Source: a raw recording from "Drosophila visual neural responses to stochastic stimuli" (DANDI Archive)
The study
The authors image neurons of the motion-detection circuit in the optic lobe of living fruit flies shown visual stimuli. They alter ion channel expression in single cell types to ask how input timing sets the speed tuning of the direction-selective T4 and T5 cells. Mi1 is an excitatory medulla input to T4.

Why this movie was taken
It is one of many recordings, here from a female control fly with no manipulation listed (Mi1_ArcLD); others have, for example, NaChBac expressed in Mi1. The single panel shows two-photon fluorescence (930 nm excitation) of the voltage indicator ArcLight in Mi1, which dims slightly on depolarisation. The clip covers 0 to 59.69 s in 195 frames, about 0.31 s apart, each averaging 4 raw frames (2661-3440 of 8497). Times assume 13 Hz; the series header says 3 Hz, taken to be an error. Frames appear already motion-corrected, which can leave black margins and jumps; bleaching is not corrected. Smoothing is 1 px and contrast fixed. Scale, orientation and the stimulus during this clip are not recorded. Voltage signals may be too small to see; horizontal stripes or uniform flicker are probably stray stimulus light. The excerpt was not chosen for its content and may be uneventful.

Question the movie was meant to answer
Does ArcLight fluorescence in control Mi1 neurons change over time during a visual stimulation session, and if so, how and where?

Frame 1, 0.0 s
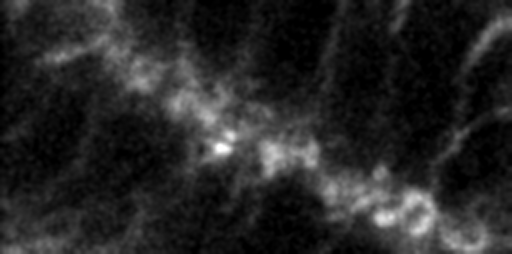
Mi1 neurons carry brightness signals through the fly's medulla, with one cell per visual column. In earlier work, each sends a neurite down its column and arborises in layers M1, M5 and M9-10 [PMC5991427]. Its main input, L1, releases glutamate, which inhibits Mi1, so when light increments hyperpolarise L1, Mi1 is released and depolarises; GABAergic inhibition also contributes to this ON response [PMC6845231]. Mi1 then excites T4 dendrites in M10, probably through acetylcholine [PMC5435463], and the timing of this input relative to slower, inhibitory ones helps set T4's direction and speed preference. This control fly should show Mi1 voltage with its normal channels, the reference for flies expressing NaChBac.

Here Mi1 arbors from neighbouring columns line up as an oblique, lumpy band, most likely layer M5. Thin neurites reach it from one side, presumably from M1, and others leave the far side towards a fainter haze of arbors, presumably M9-10. M1 itself would look like a thicker, striped palisade. The ring-like profiles at one end of the band could be branches around a column core or swollen processes cut in section, since ArcLight marks only membrane.

Brightness differences between arbors reflect expression, membrane density and focus as much as voltage, so this frame is only a baseline. Depolarisation would appear as slight dimming within the same arbor.

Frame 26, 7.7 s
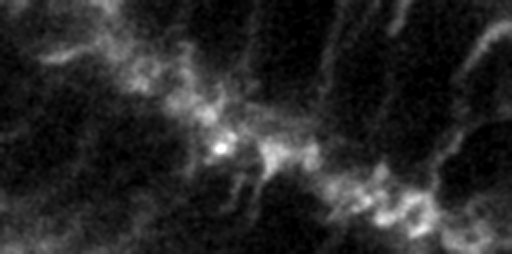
The whole Mi1 field dims and recovers together during these 7.7 s, and nothing marks the change as voltage. Between 3.7 and 4.3 s arbors, thin neurites and faint processes all lose about 18% of their fluorescence, keeping their shapes. A second dip at 6.5 s reverses within 0.3 s. Shared depolarisation would dim ArcLight, but in cultured cells ArcLight loses 30-40% for 100 mV [PMC4242678], so every column would have to swing by roughly 50 mV at once. A fluctuation in excitation or light collection is much more likely.

Mi1 anatomy barely changes. The two thin neurites leaving the band sharpen over the first 1-2 s, a slight settling of the living brain, and then keep their form. On the band's other side a thin neurite meets the arbor with the ring. It bends a short way out, where two processes join it, an upper limb and a fainter curved side process. Neurites on both sides argue against the terminal M9-10 layer and fit M5.

Mi1 may still be signalling: its light responses can be brief, and averaging over about 0.3 s would shrink small ArcLight changes.

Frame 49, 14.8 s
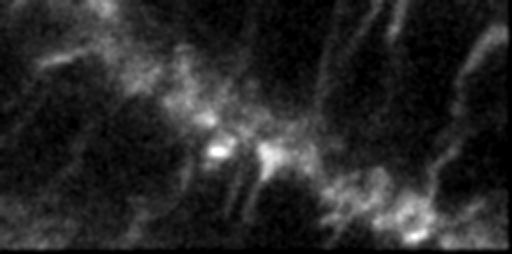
Mi1 arbors hold steady until about 13.8 s, then the brain moves, and I can't isolate a voltage response. From 14.2 s a slanting neurite that was out of section appears on the side where the ring's neurite arrives, and by 14.8 s it is clear. The wedge-shaped mid-band arbor and the brightest knot gain brightness relative to the rest, the arbors around the ring lose bright knots, and the side process fades from the bend while the upper limb stays joined. Depolarisation should dim ArcLight without redrawing a cell's outline, so this mixture fits a new depth. The opposite alignment margins at 12.3 and 14.8 s show in-plane movement too, probably from the fly's muscles or pulsing haemolymph. Local voltage changes could be hidden beneath it.

The ring's central gap narrows as its wall changes shape, as expected if the section passes through another part of it. Its lumpy wall suits Mi1 branches encircling a column's core as well as a swelling; in the developing medulla, Mi1 processes form a grid around the central R7 and R8 growth cones [PMC12346307].

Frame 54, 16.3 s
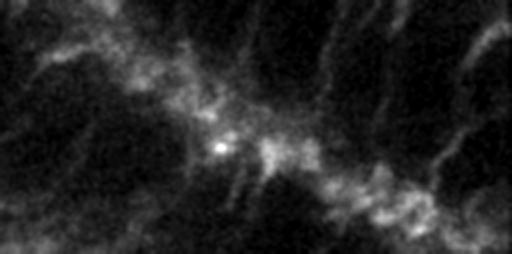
The brain swings furthest out of its usual depth at 15.1 s and returns within about 1.5 s, and Mi1 again shows no voltage signal I can separate from this. The slanting neurite peaks at 15.1 s and has nearly gone by 16.3 s, while the arbors around the ring regain knots and the ring's gap reopens. That supports reversible displacement.

The two neurites leaving the band respond in opposite ways. The one joined to the wedge-shaped arbor is strongest at 15.7 s and drops back to its usual faintness by 16.3 s, while its neighbour, weakest at 15.1 s, sharpens. Depolarisation could dim one column and spare another, but it would not exchange the outlines of adjacent neurites, so tilted processes passing through the section explain this better. On the other side of the band the upper limb almost disappears by 16.3 s as the side process returns.

The whole field is also about 10% dimmer at 15.1 and 16.3 s, faint processes included. That shared change is separate from the redrawing and probably comes from excitation or light collection.

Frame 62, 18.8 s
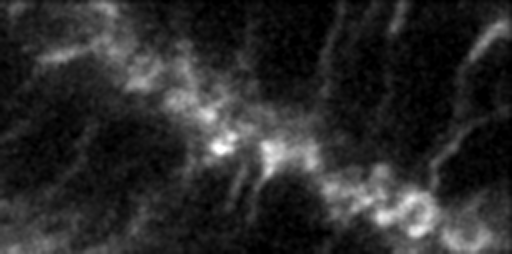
The Mi1 arbors finish settling, and the whole field then brightens together without a voltage signal I can identify. From 16.3-16.6 to 18.8 s arbors, thin neurites and the faint haze beyond the band all gain about 20%. Shared hyperpolarisation would brighten ArcLight, but a rise this large and uniform would need an implausibly big voltage change in every column, so recovery of excitation or light collection is more likely.

Beneath it, the anatomy returns to its earlier arrangement. The upper limb, which had almost disappeared, is traceable again by 17.5 s, and the side process also reaches the bend. The brightest knot and the wedge-shaped arbor lose the extra brightness they had during the displacement. The neurite joined to the wedge stays faint but present beside its stronger neighbour.

By 18.8 s the ring has a more continuous wall around a dim centre and the arbor beyond it is a cup. A second curved arbor next to the ring is compatible with Mi1 branches surrounding neighbouring column cores, though sectioned swellings remain possible.

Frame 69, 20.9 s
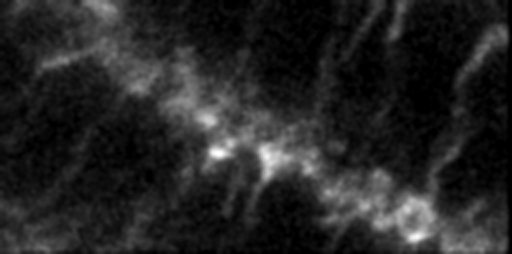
The Mi1 arbors stay almost unchanged until about 20.3 s, then the brain shifts again, and I still can't isolate a voltage response. Of the two parallel neurites below the mid-band arbors, the one continuous with the wedge-shaped arbor strengthens slightly by 20.9 s, whereas its neighbour, sharp at 19.7-20.3 s, loses about 40% of its contrast. Opposite voltage changes in adjacent columns are possible, but ArcLight would hardly redraw a neurite. More likely the two processes tilt through slightly different depths.

By 20.9 s the cup beyond the ring has lost its outline, the slanting neurite on the band's other side is back, and the side process has gone from the ring neurite's bend. The wedge and ring brighten relative to their neighbours. This is the same redrawing as at 15.1 s, so the section has probably been carried back to a similar depth. The ring's round wall with a dim centre fits either branches around a column core or a swelling with labelled membrane.

The whole field also dims by about 15% between 20.0 and 20.9 s. Because the depth changes at the same time, I can't apportion that dimming.

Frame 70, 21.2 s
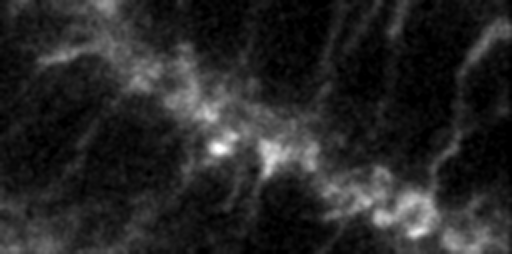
The Mi1 arbors are already moving back towards their usual depth, and this single 0.3 s step shows no voltage change I can separate from that. The wedge-shaped arbor and its neurite dim, as depolarisation would make ArcLight do. At the same moment, though, the lobe beside the wedge regains a compact outline, the neighbouring neurite strengthens, the slanting neurite across the band loses nearly half its contrast and the side process begins to return at the bend. Mixed gains and losses of shape among neighbouring columns fit a returning depth better, though a small voltage component could be hidden in the wedge's dimming.

The ring, round at 20.9 s, is already less even, with a knot alongside. That is too fast for remodelling of the arbor and suggests a structure whose profile varies over a small depth. The long neurite meeting it is nearly continuous along its bent course. The lumpier wall leans slightly toward branches around a column core, without excluding a swelling.

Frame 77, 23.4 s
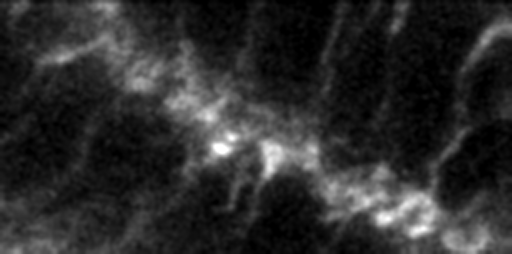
The Mi1 arbors are back at their usual depth by 21.8 s and stay there, while the whole field brightens together; no voltage change stands out. The cup regains its outline, the slanting neurite sinks to a trace, and the side process again curves into the ring neurite's bend, where it meets the upper limb. Both return within a second of the 20.9 s displacement, which fits a brief push on the tissue.

From 21.2 to 23.4 s arbors, thin neurites and faint processes all gain about 20%, with a partial dip at 22.8 s. A synchronised hyperpolarisation would brighten ArcLight, but so large and uniform a rise would need an implausible voltage change in every column. The arrangement does not change with it, so excitation or light collection is the likelier source.

The wedge's dimming at 21.2 s belonged to the returning depth, since it simply goes back to its usual level relative to its neighbours. The bend of the long neurite is a Y-shaped meeting, so one cell may fork there or two may cross; which cell supplies the ring is uncertain.

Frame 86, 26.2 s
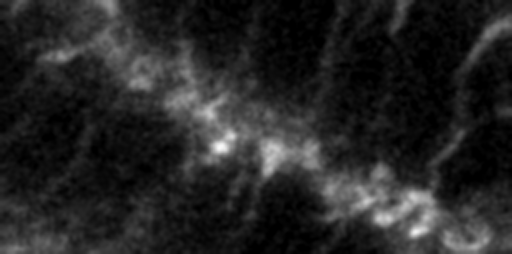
The Mi1 arbors keep their arrangement, apart from a jolt lasting one frame, and then dim together; no local voltage response stands out. At 24.3 s the shapes change briefly in the opposite sense to the 15.1 and 20.9 s displacements: the side process is crisp and the upper limb faint. By 24.6 s this has reversed, so the brain can probably move both ways from its usual depth.

Between 24.3 and 26.2 s, with a partial recovery at 25.5 s, arbors, thin neurites and the faint haze all lose about 15%. Shared depolarisation would dim ArcLight, but here the shapes survive and thin neurites dim as much as arbors. The size would require tens of millivolts in every column at once. A change in excitation or light collection is more likely.

The ring and cup look crisper or more broken in single frames, but these differences are no larger than frame noise and the two don't trade off. I therefore wouldn't read them as arbors lying at different depths.

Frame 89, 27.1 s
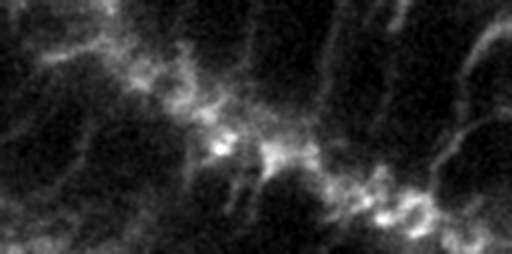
The whole Mi1 field brightens by about 20% between 26.2 and 27.1 s, and no local voltage response stands out. Arbors at both ends of the band gain equally, and thin neurites and faint processes rise with them. Shared repolarisation would brighten ArcLight, yet the reversal is as large and uniform as the preceding dimming, so it probably has the same source in excitation or light collection. A small voltage component could still be hidden.

The brain also shifts slightly at 26.5-26.8 s, in the same sense as the brief jolt at 24.3 s, and has returned by 27.1 s. The ring remains a loop and the cup remains recognisable throughout. This small excursion therefore moves the section without redrawing the arbors as the 15.1 and 20.9 s displacements did.

The side process now runs clearly through the bend towards the ring, and the upper limb still reaches the same bend. A fork of one cell, or a meeting or crossing of two, remains unresolved.

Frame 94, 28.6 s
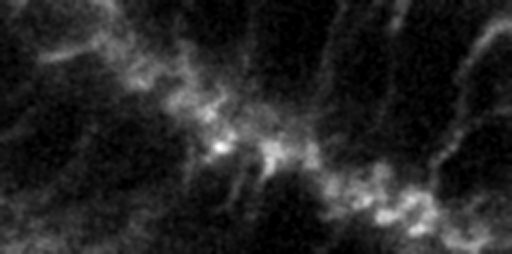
The Mi1 arbors keep their arrangement while the whole field flickers, and no local voltage response stands out. From its 27.1 s peak the fluorescence drops by about 13% at 27.4 s, recovers by 28.0 s and falls again by 28.6 s. Arbors, thin neurites and faint processes follow the same course, and the wedge's neurite fades no more than its neighbours. Shared depolarisation would dim ArcLight this way, but such large swings in every column within 0.3 s would be implausible for Mi1, whose anatomy meanwhile stays in place. Excitation or light collection is the likelier source, and it would mask responses of a few percent.

The ring looks knotted in some frames and smoother in others, and the cup's rim varies too. These single-frame differences are within noise, so they are evidence neither for remodelling nor for a change of depth.

Both limbs still meet at the ring neurite's bend. Their relative clarity varies from frame to frame without a lasting change, so it doesn't show which supplies the ring.

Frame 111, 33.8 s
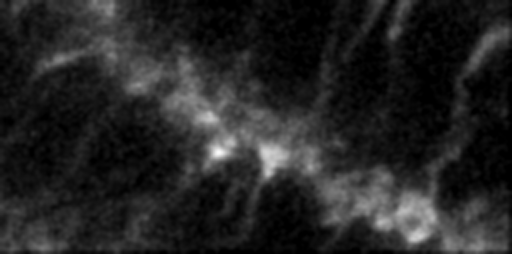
The Mi1 field goes through its deepest shared dimming so far, and then the brain shifts; neither shows a voltage response I can isolate. At 32.0 s arbors, thin neurites and faint processes are all about 15% below average, down some 20% from 31.4 s, and they recover by 32.9 s. The arrangement does not change, so this is not a new depth. A shared depolarisation would have to be implausibly large, so excitation or light collection probably varied.

By 33.8 s the tissue itself has moved. The arbors between mid-band and the ring lose their knots and spread into a haze, while the wedge brightens relative to the rest, its neurite sharpens, its neighbour's fades and the slanting neurite appears on the opposite side. The ring's gap partly fills and the cup breaks up. The same set of changes accompanied the 15.1 and 20.9 s displacements, so the brain has been carried to much the same place again, perhaps by body-muscle contractions, though nothing here shows the cause.

The side process again vanishes from the bend while the upper limb stays joined, as in both earlier displacements. It probably lies at a slightly different depth from the limb.

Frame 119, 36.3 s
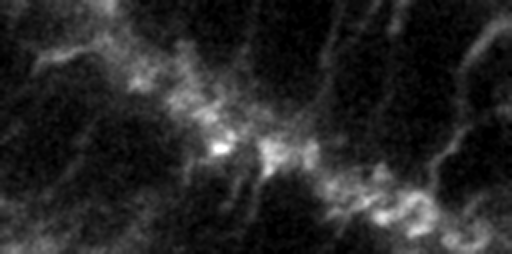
The brain stays displaced until about 34.8 s and then settles over roughly the next second, with no voltage response I can separate from that. The displacement is greatest at 34.2 s. The ring's gap reopens from 35.1 s, the neurite beside the wedge's own regains its contrast by 35.7 s, and the haze between mid-band and the ring resolves into strands again. The cup regains a curved rim by 36.3 s. Repolarisation would brighten ArcLight, but it would not carve haze into separate branches. The displacement lasted longer than the one at 20.9 s, as if the push was held before the tissue relaxed, though the cause isn't visible.

The slanting neurite is still slightly stronger at 36.3 s than before the movement, so the section is probably not back at exactly its earlier depth.

At the ring neurite's bend the side process reappears by 35.4 s. The upper limb weakens at about the same time, as it did after the 15.1 s displacement, but remains traceable. The two processes probably pass through the section at slightly different depths; a fork or a crossing remains possible.

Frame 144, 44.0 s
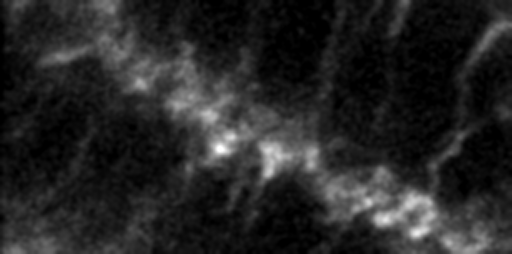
The brain moves again between 39.1 and 41 s, this time in the opposite sense, and no voltage response stands out. A margin opens on one side from 39.4 s, showing in-plane displacement, and the arbors between mid-band and the ring brighten by up to 10% relative to the rest as the brightest knot, the wedge and the wedge's neurite weaken. The change is greatest at 40.6 s and has mostly reversed by 41.5 s. Local depolarisation at the wedge could dim it, but the knot loses its shape and the side process stays clear, unlike in the three earlier displacements. The section has probably moved the other way in depth. Nothing here shows what pushed it.

On either side of this the Mi1 arbors hold their arrangement, with the ring a loop and the cup beyond it. The slanting neurite seen during the earlier displacements stays close to invisible.

The whole field also dims at 40.6 and 43.1 s, by about 10% or more, arbors and faint processes alike. The 43.1 s dip comes without a change of shape, so excitation or light collection is the likely source. Few-percent signals could be missed beneath it.

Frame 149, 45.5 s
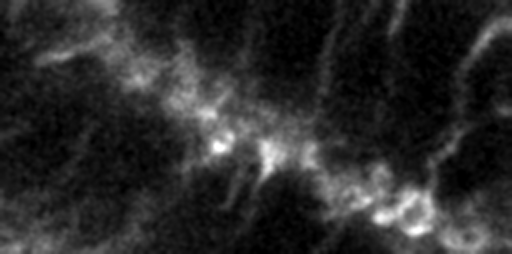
The Mi1 arbors keep their arrangement and brighten together, with no local voltage response. Between 44.0 and 45.5 s the fluorescence rises by about 15% along the band and in the thin and faint processes. Hyperpolarisation would brighten ArcLight, but every column would have to change by tens of millivolts together, so excitation or light collection is the likelier source.

The ring's gap is among the clearest so far, with a smooth wall at 45.5 s, and the cup beyond it is rimmed. Hollow profiles in neighbouring arbors fit branches around column cores, though swellings with labelled membrane would look similar. The brightest mid-band knot resembles a small loop in this one frame, too briefly to count as another hollow arbor.

Both processes still meet at the ring neurite's bend. Their relative clarity changes between 44.9 and 45.5 s, but only within frame noise, so it does not show a switch from one to the other.

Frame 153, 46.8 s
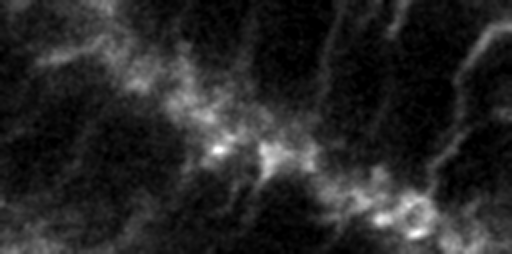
The Mi1 arbors dim together by about 13% from 45.5 to 46.8 s while their arrangement holds, and no local voltage response stands out. The bright arbors, the wedge among them, and the faint processes fall together, reversing the preceding rise. Shared depolarisation would dim ArcLight, but the size and uniformity again point to excitation or light collection, with room for a small voltage component.

The small mid-band loop is gone by 45.8 s, leaving a bright knot with a fainter lobe, and the ring looks less smooth. The ring still has its dim centre and the cup stays recognisable, so nothing indicates that the section has left its usual depth or that an arbor has changed shape. The ring remains the better evidence for Mi1 membrane surrounding a hollow.

The upper limb is especially clear at the ring neurite's bend at 46.8 s, with the side process still detectable. The two meet or cross there, or one cell forks; this interval doesn't decide between them.

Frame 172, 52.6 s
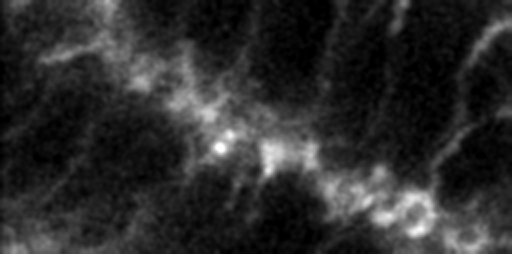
The Mi1 field fades deeply and recovers while its anatomy holds, with no local voltage response. Fluorescence peaks at 48.3 s and falls by about 22% to its minimum at 50.2 s. It returns to average by 51.4-51.7 s and reaches a brief high at 52.6 s. At 50.2 s both halves of the band, the thin neurites and the faint haze are all about 12-16% below average, and the arbors keep their shapes, so refocusing doesn't explain it. Shared depolarisation would dim ArcLight, but this swing would need tens of millivolts in every column, starting from rest and ending above it. Excitation or light collection is the likelier source.

This matters for the biology, because a full-field light response in all columns would also be shared. At this noise level a response of a few percent would be lost, whichever way it went.

At 52.6 s the ring has an even wall and the cup surrounds a dim centre, as expected when more light is collected. The ring neurite's two processes both reach the bend, leaving fork, meeting and crossing possible.

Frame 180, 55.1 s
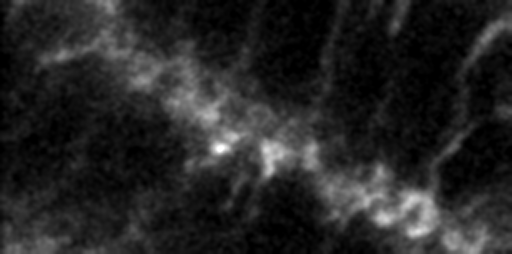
The Mi1 arbors keep their arrangement while the whole field brightens to a peak at 54.2 s and dims by about 16% by 55.1 s. No local voltage response stands out. Both halves of the band and the faint processes follow the same course, and the strands between mid-band and the ring fade no more than the rest. That is the direction shared depolarisation would push ArcLight, but the size and uniformity again fit excitation or light collection better, with a small voltage component possibly hidden.

The ring stays a loop around a dim centre and the cup stays beside it. Their walls look rounder when the field is bright and lumpier when it is dim, as fewer collected photons would make them appear, so I wouldn't read this as depth or remodelling. The slanting neurite remains close to invisible, which also argues against a return to the depths reached at 15.1, 20.9 and 33.8 s.

The side process and the upper limb both meet the ring neurite's bend. One forking cell and two cells meeting or crossing remain equally possible.

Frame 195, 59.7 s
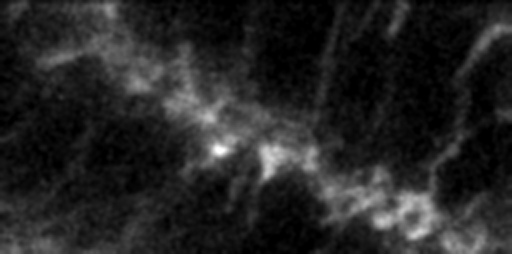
The Mi1 arbors keep their arrangement to the end of the clip while the whole field flickers, with no local voltage response. Fluorescence is high at 56.0 s, drops by about 16% by 57.2 s, recovers by 57.8-58.2 s and is low again at 59.7 s. Shared depolarisation followed by repolarisation could produce that sequence in ArcLight. But both halves of the band and the faint processes fall together, and each swing would need tens of millivolts in every column, so excitation or light collection is the likelier source.

The section has drifted slightly. In the last 10 s the wedge, the ring and the slanting neurite are a little stronger, relative to the rest, than in the quiet stretches of the first half. The drift is a small fraction of the abrupt displacements.

Over the whole minute, then, this control fly shows stable Mi1 anatomy, four brief movements and a shared flicker of about 6%. Average brightness falls by about 4%, as mild bleaching might produce. That doesn't mean Mi1 was silent: few-percent responses would probably need the shared flicker removed and averaging over repeated stimuli to emerge.

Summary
Mi1 neurons relay brightness through the fly's medulla, one per visual column. In earlier work, light increments release Mi1 from L1's glutamatergic inhibition, with GABAergic inhibition contributing [PMC6845231]; Mi1 depolarises and excites T4, helping set its speed tuning. ArcLight in the Mi1 membrane should dim slightly on depolarisation.

Here arbors of neighbouring columns form one medulla layer, most likely M5, with neurites presumably running towards M1 on one side and M9-10 on the other. Their arrangement stays stable for the whole minute. The living brain displaces it briefly near 15.1, 20.9 and 34.2 s, each time revealing much the same set of shapes, and in the opposite sense at 39.1-41 s. Each displacement reverses within one to two seconds. Between them, the whole field flickers by about 6% without changing shape, with dips of 10-15% below average at 4.3, 32.0 and 50.2 s. Nothing resembles growth or remodelling.

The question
Partly answered. ArcLight fluorescence changes in three ways. First, all of it rises and falls together: arbors at both ends of the band, thin neurites and faint processes scale alike. ArcLight loses 30-40% for 100 mV in cultured cells [PMC4242678], so these swings would need tens of millivolts in every column at once. The same flicker occurs in another recording of this fly and in a second control fly, but hardly at all in a third, so excitation or light collection is the likelier source, though a shared voltage component can't be excluded. Second, the displacements redraw the wedge, ring, cup and thin neurites locally, which indicates depth. Third, brightness falls by about 4% over the minute, as mild bleaching might produce. With the shared flicker removed, regions along most of the band vary by only about 1.5-3% between displacements. No local voltage response stands out, but without stimulus times responses of a few percent can't be tested, so Mi1 silence isn't shown.

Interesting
First, Mi1 membrane forms hollow profiles, most persistently the ring, and ring-like arbors also occur in this layer in another control fly. These could be branches around a column core or a swelling cut in section. I'm confident of the ring, but unsure of its identity. A fine z-stack with a column-core marker, or sparse labelling, would distinguish them.

Second, two processes meet at the bend of the neurite reaching the ring. The side process disappears in each of the 15.1, 20.9 and 34.2 s displacements while the upper limb mostly persists, so they probably lie at slightly different depths. One cell may fork there, or two may cross or meet; multicolour single-cell labelling or electron microscopy could trace it.

Third, three displacements reached nearly the same place, as if one repeated action pushed the brain. Body-muscle contraction or haemolymph movement could do this. I'm confident of the movement, but its cause is a guess. Filming the fly's body while imaging a voltage-insensitive membrane marker alongside ArcLight would test this, and would separate movement and shared flicker from voltage.

